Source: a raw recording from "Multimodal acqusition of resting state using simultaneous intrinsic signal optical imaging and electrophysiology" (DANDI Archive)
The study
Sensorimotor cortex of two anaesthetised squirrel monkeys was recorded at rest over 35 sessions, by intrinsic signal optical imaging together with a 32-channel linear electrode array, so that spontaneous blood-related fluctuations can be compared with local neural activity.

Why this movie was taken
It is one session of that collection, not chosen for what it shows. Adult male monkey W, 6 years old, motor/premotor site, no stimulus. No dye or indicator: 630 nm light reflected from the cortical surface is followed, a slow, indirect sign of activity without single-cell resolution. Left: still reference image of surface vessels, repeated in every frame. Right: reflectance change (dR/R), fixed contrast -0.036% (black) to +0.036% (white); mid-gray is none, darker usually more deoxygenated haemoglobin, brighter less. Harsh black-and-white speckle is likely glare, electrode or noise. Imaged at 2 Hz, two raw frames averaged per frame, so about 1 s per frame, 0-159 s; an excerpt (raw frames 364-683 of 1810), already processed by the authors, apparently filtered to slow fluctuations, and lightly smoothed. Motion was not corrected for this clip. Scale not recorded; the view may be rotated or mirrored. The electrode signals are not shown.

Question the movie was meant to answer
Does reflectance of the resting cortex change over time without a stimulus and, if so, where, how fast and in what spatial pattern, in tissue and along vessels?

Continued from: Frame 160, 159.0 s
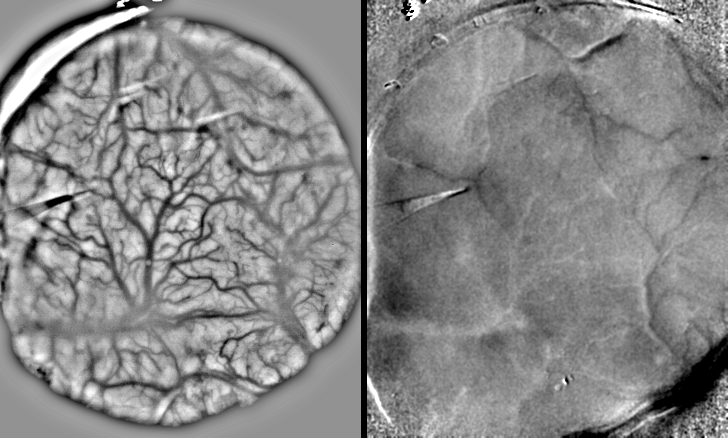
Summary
The resting cortex balances oxygen use by neurons and glia against inflow from arterioles, while surface veins drain the blood. At 630 nm, dark tissue probably holds more deoxyhaemoglobin or more blood, and bright tissue less.

Without a stimulus, this balance shifted repeatedly. In the first 40 s, tissue around the large trunk and curved vessel went through roughly 20 s swings, which later became irregular. By 54 s a patch between these vessels was dark while tissue beyond the trunk was bright. At 71 s large domains opposed each other.

From 90 to 99 s the bed beside the trunk had an oxygenated surge and faded as its vein-like network brightened, while tissue beyond the trunk darkened. That opposition returned more strongly at 125–134 s. By 159 s most tissue contrast was weak and the trunk brightened after its tributary. The trunk is probably a vein, but several of its reversals did not follow simple drainage, so venous volume, drainage from elsewhere or movement probably contributed.

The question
The movie answers this partly. Reflectance does change without a stimulus, in tissue and along vessels. Tissue changes over several seconds to tens of seconds, in broad domains and smaller patches with different phases, as 54, 99 and 134 s show. Vessels change as thin, branching lines, often opposite to adjoining tissue: the marginal part of the curved vessel runs almost in antiphase to the territory it encloses (correlation about -0.8).

The speed is less certain. Dominant periods range from about 19 s in the bed beside the trunk to 45 s near its junction, but almost all the signal lies between 0.01 and 0.1 Hz, and noise outside the cortex has a similar time scale. The processing therefore shapes the apparent period and would hide faster changes.

The opposition between regions is also not decisive. The average over the whole frame is nearly flat, here and in two other sessions, as if the shared signal had been removed; in functional MRI this can by itself create opposing regions [PMC4923135]. A body-wide drive is therefore not excluded. Movement looks minor overall: a shift of the whole field would outline the entire vessel network, a pattern that explains at most about 2% of the fine contrast in any frame, against 11% in a session with a visible shift. It can still sharpen vessels near the window edge. The movie cannot tell whether neurons, vasomotion or systemic physiology drives the fluctuations.

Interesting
1. Tissue beyond the trunk repeatedly forms compact dark patches: near the junction at 82–97 s, nearer the middle of the trunk at 104–110 s, and farther along it at 125–139 s. They are neighbours, spread over about a quarter of the window, not one recurring spot. Another session of the same cortex shows similar patches. They could be microvascular units with unstable inflow or high oxygen demand, taking turns. Confidence is moderate for the recurrence, low for the cause. Imaging at two wavelengths, with local electrode recordings, could separate oxygenation, volume and activity.

2. Opposing domains often meet sharply at the trunk (99, 134 s). Separate feeding arterioles may supply each side. Confidence is moderate that the two sides differ in phase, low for the supply boundary and for true opposition, since removal of the shared signal can exaggerate it and trunk movement can sharpen it. Data before that step, angiography with arteriolar flow mapping, or brief occlusion of one feeder would test it.

3. Along the long branch, the outer segment usually changes 2–3 s before the inner one, in brightening and darkening alike, as blood passing downstream would. Yet the trunk itself can lead the branch (142–147 s). Venous volume changes or blood from other tributaries may add to transit. In human cortex, slow haemoglobin oscillations also show phase shifts of seconds within small regions, perhaps a local travelling wave [PMC6099526]. Confidence is low, with few cycles seen. Lag maps, vessel diameters and laser speckle or Doppler flow could separate transport, dilation and movement.

